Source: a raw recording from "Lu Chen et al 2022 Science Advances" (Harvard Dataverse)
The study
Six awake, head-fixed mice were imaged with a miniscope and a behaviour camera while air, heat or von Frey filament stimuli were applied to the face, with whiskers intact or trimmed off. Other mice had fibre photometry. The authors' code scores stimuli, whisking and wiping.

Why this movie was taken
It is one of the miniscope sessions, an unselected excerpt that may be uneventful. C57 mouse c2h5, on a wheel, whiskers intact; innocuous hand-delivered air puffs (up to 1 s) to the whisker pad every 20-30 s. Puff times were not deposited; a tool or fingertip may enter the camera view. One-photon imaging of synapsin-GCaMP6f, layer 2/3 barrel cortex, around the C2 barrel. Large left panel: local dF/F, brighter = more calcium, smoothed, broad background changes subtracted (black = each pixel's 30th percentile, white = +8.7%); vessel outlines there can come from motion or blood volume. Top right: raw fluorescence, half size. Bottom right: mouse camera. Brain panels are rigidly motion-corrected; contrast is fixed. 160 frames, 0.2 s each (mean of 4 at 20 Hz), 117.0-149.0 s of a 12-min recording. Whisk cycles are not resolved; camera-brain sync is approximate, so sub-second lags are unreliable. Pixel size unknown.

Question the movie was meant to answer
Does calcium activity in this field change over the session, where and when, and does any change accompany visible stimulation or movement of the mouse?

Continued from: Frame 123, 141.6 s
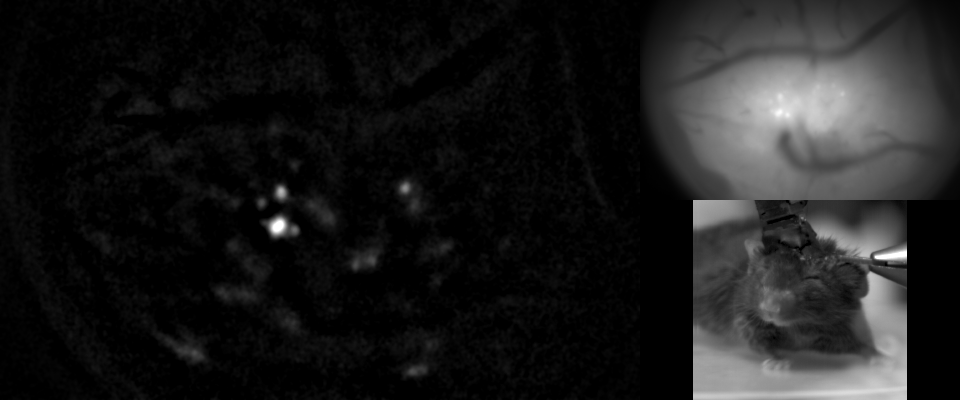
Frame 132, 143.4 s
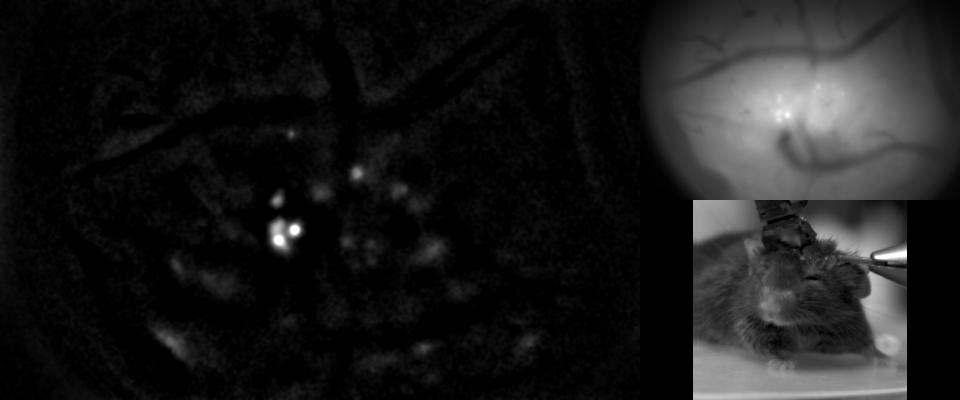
The whole imaged field brightens briefly after the defensive reaction, and layer 2/3 then hands its strongest activity to neighbouring neurons. Diffuse raw fluorescence peaks at 141.8 s, about 10% above its level at 141.4 s, and most of the rise is gone by 142.6 s. That rapid rise and decay suits GCaMP6f reporting a short population and neuropil response; unlike the first, it is not prolonged by stepping.

The long-dominant neuron, already easing in the raw image since about 140.5 s, dims clearly after 142.4 s, while the cell beside it climbs from 142.2 s to match or exceed it by 142.8 s. A third neuron emerges on the dominant cell's other flank from 142.2 s, separates clearly by 142.8 s and is among the brightest by 143.4 s. Opposite changes in touching cells favour spiking over brain motion. Because the decline began first, inhibition from the rising cells cannot explain all of it. Across the gap the previously bright cell weakens, and a neuron nearer the large vessel rises from 143.2 s.

The mouse holds its forepaw nearly still and its eye remains narrowed or shut, with no tool near the face. This cellular handover therefore fits arousal or unresolved whisking better than stepping, though it follows the diffuse pulse by under a second.

The vessels darken again from 142.6 s, lowest near 143.0 s, while diffuse fluorescence falls. Brighter neuropil cannot cause that; delayed blood volume fits better, with a focus shift not excluded.

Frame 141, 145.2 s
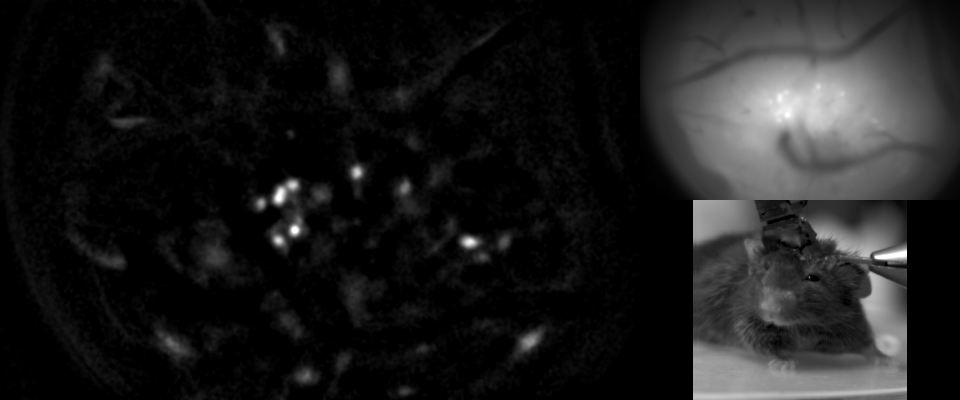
Layer 2/3 grows steadily more active while the mouse sits with its eye shut, then recruits still more cells as the eye reopens. Diffuse raw fluorescence climbs about 8% between 143.4 and 145.2 s, although the forepaw stays planted and no tool is present. Locomotion is therefore not required for a field-wide rise; arousal building before movement or unresolved whisking could drive it, and falling blood volume may add a little.

The pair that dominated at 143.4 s weakens unevenly, its outer member more. The neuron above them, weak until 144.0 s, is bright by 144.4 s. A cell across the gap peaks at about the same time, while the neuron nearer the vessel dims and partly recovers by 145.2 s. These opposite changes favour spiking over brain motion.

The eye stays shut through 144.8 s and is partly open at 145.0-145.2 s, a longer closure than in the first reaction. Over those frames new cells flank the upper neuron and a distant group, barely visible at 144.8 s, brightens, with matching raw points.

The dark vessel outlines largely vanish between 143.6 and 144.4 s, while the tissue around them is brightening. Brighter neuropil would make vessels look darker, so it cannot be the cause; recovering blood volume or a focus shift fits better. The curved peripheral streaks also suggest motion.

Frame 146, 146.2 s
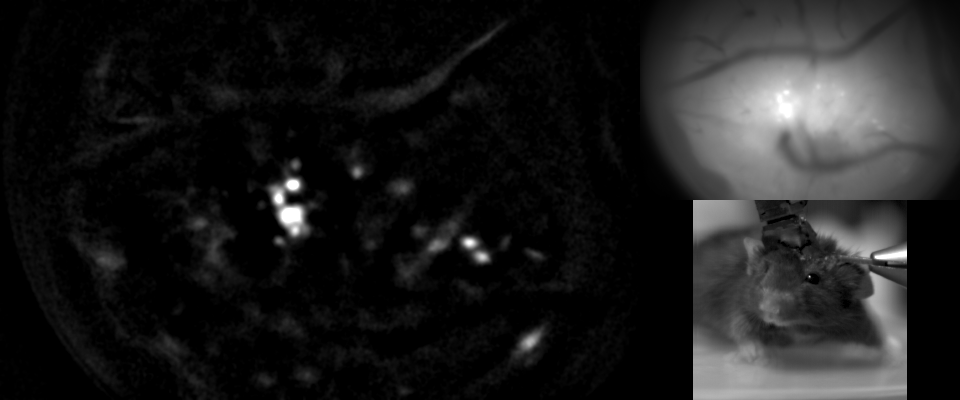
Layer 2/3 reaches its broadest activity of the movie so far as the mouse begins to move again, with one site firing most strongly. Roughly 17 foci are clearly active by 145.8 s, against a handful early in the movie, and diffuse raw fluorescence stays high. Between the upper neurons and the lower pair in the main group, a diffuse patch appears at 145.6 s, becomes compact by 145.8 s and is the brightest site in the field by 146.0-146.2 s. The matching raw point also brightens, so this is probably one neuron, or a tight cluster, firing a sustained burst. The lower pair's outer cell and two isolated cells across the gap dim, so the change is selective rather than a general gain. In the distant group, a second cell joins the first by 145.6 s, but the oblique streak beside it fluctuates and may be a vessel edge.

The mouse opens its eye wider and lifts its planted forepaw at about 146.0 s, with no tool present. Arousal, whisking or preparation to move could drive the burst; its slight lead over the paw is within the synchrony uncertainty. The large vessel turns relatively bright from 145.6 s although the tissue is not dimming, so lower blood volume or a focus shift is likelier than dimmer neuropil.

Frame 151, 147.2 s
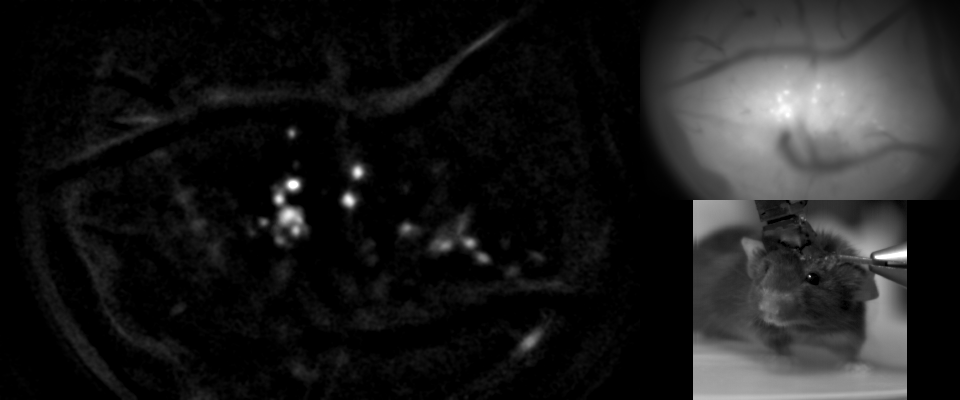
Layer 2/3 shifts from one dominant focus to a more distributed set of neurons as the mouse starts stepping. The bright focus weakens from 146.6 s and by 147.0 s breaks up into several adjoining points, so a tight cluster of cells is likelier than a single neuron. Across the gap, a neuron undetected at 146.2 s appears at 146.6 s and, with its previously weak neighbour, is bright by 147.0 s. A small cell nearer the large vessel also emerges at 146.6 s and persists, while the distant pair dims and diffuse patches fade. Diffuse raw fluorescence crests at 146.6-146.8 s, about as high as after the first flinch although no tool is present, then begins to fall.

The forepaw leaves its planted position, then the limbs swing and the trunk shifts, with the eye open. Locomotor arousal or whisking probably drives the new recruitment, with points across the gap also clearer in the raw image. However, paired bright and dark vessel edges develop from 146.6 s, so brain movement or a focus shift may exaggerate how sharply and synchronously these cells appear.

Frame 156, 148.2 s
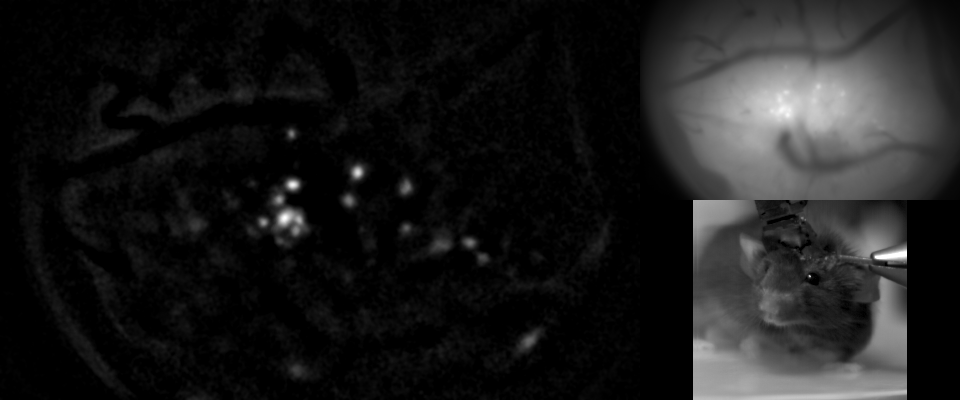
Layer 2/3 keeps most of its active neurons firing as the mouse runs, but the field-wide signal subsides. Diffuse raw fluorescence falls by about 5% between 147.2 and 148.2 s while stepping continues, so running does not sustain its opening surge. The tight cluster in the main group and the cells above it stay bright throughout, so their spiking is being renewed. Across the gap, the upper neuron remains strong while its lower partner fades progressively after 147.4 s. A nearby cell farther out, very faint at 148.0 s, is distinct by 148.2 s; the same site was bright during the run at 137.3-139.3 s. These opposite changes favour cell-specific firing. The distant diffuse patch and oblique streak fade, leaving a small compact pair.

The forepaws swing and replant repeatedly, with the eye open and no tool near the face. Continued running thus neither recruits the whole field nor explains which cells fire.

The bright vessel edges fade as a continuous dark outline strengthens, about two seconds after movement began. Because the surrounding tissue is dimming, brighter neuropil cannot be the cause; increased blood volume fits better, and may itself account for part of the field's dimming. A remaining focus shift is not excluded.

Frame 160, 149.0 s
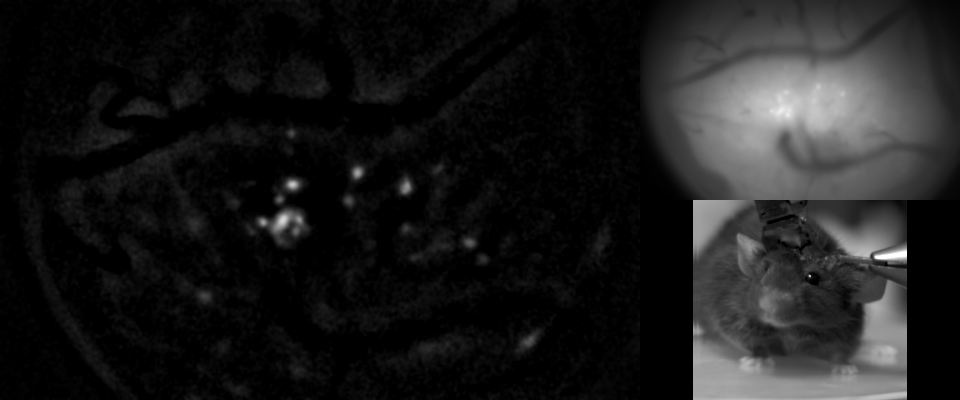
Layer 2/3 begins to contract its active set as the mouse slows. The tight cluster in the main group stays bright to 149.0 s, so its cells are still firing, while the cell above it weakens only slightly. The isolated neuron nearest the large vessel fades to a faint point, as do the upper neuron across the gap, its lower partner and the distant pair, all gradually. The cell farther out that had reappeared at 148.2 s strengthens to about 148.6 s before easing slightly, arguing against a uniform loss of focus.

The mouse plants one forepaw from 148.4 s and the other by 148.6 s, then repositions the second by 149.0 s, with its eye open and no tool present. Diffuse fluorescence has fallen close to its level before the second reaction, so reduced locomotor or whisking drive could explain the narrowing.

The dark vessel outline extends along further branches, two to three seconds after movement began, while the tissue dims, again fitting increased blood volume. Across this excerpt the cells carrying the signal keep changing and the extent of activity varies too, from a few foci at first to about 16 after 145 s. A diffuse field-wide rise follows both probable puffs, but it also accompanies stepping, so it cannot be called purely sensory.

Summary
Layer 2/3 of barrel cortex receives whisker input through brainstem, thalamus and layer 4. Local inhibition keeps its firing sparse, while whisking and arousal modify it; GCaMP6f reports the resulting calcium. At 117.0 s one central cluster dominated as the mouse sat still. At 121.2 s, with a hand or puffer beside its face, the mouse blinked and flinched. The whole field then brightened, peaking at 122.0 s, and scattered groups joined from 122.2 s. During stepping, activity changed cells, then narrowed by 125.9 s. Neurons of a row across the gap from the cluster surged as the mouse stopped (128.5-129.5 s); after a brief blink at 130.7 s, the neuron dominant at 117.0 s fired again (131.5 s). Activity quieted by 135.5 s. Renewed stepping raised the diffuse signal and re-recruited the row (136.1-137.9 s). A second defensive reaction began at 140.9 s, followed by a second field-wide pulse at 141.8 s and a handover between adjacent cells at 142.2-143.4 s. Activity then grew while the mouse sat still, reaching its broadest from 145.8 s, and receded during stepping to 149.0 s. Cells were thus reused in shifting combinations, on top of a diffuse signal tied to defensive reactions, movement and probably arousal.

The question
Largely yes, within these 32 s. Two kinds of change occur. Single cells change continually: compare the central cluster at 117.0 s, distributed foci at 124.6 and 136.7 s, and the group across the gap at 143.4 and 149.0 s. In addition, the raw field as a whole brightens by about 17% after the first reaction (121.6-122.0 s) and 10% after the second (141.6-141.8 s), in displayed brightness, which is not calibrated dF/F. Background subtraction hides these rises in the local map. Stepping from 135.3 s brings a slower rise of about 8%. The rises trail the visible behaviour by roughly half a second, within the synchrony uncertainty. They do not isolate a puff response: a similar rise accompanies reactions in a whisker-trimmed mouse of this dataset, so whisker deflection is not required and arousal or movement probably contributes. The diffuse signal also climbs while the mouse sits still (143.4-145.2 s), strong cellular activity arises at rest (131.7 s), and activity narrows during running (125.9 s). Only two probable stimuli were visible, with no puff times, and change across the 12-min session cannot be judged.

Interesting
1. One neuron dominated from 137.3 s, began to ease at about 140.5 s in the raw image, and dimmed clearly after 142.4 s as adjoining cells rose. The decline began before its neighbours rose, which weakens a simple account of competition through inhibition. I am fairly sure of the handover, much less of its mechanism. Two-photon imaging of the same cells while silencing parvalbumin or somatostatin interneurons would test it.

2. Vessels darkened relative to tissue about two seconds after each reaction or run began, by up to about 2%, and not in step with the diffuse calcium rise. This could be increased blood volume or a slow focus shift. I am sure that the two signals are separate in time, less sure of the cause. Reflectance imaging at a haemoglobin-absorbing wavelength alongside calcium would separate them.

3. Two compact neurons surged at 131.5-131.7 s with the paws still and no tool present, under a second after a brief partial blink. They may reflect an arousal shift, facial movement, unresolved whisking or coincidence. I am fairly confident of the blink and the surge, unsure of their link. High-speed whisker and eyelid video with pupil tracking, over many spontaneous blinks, would test it.

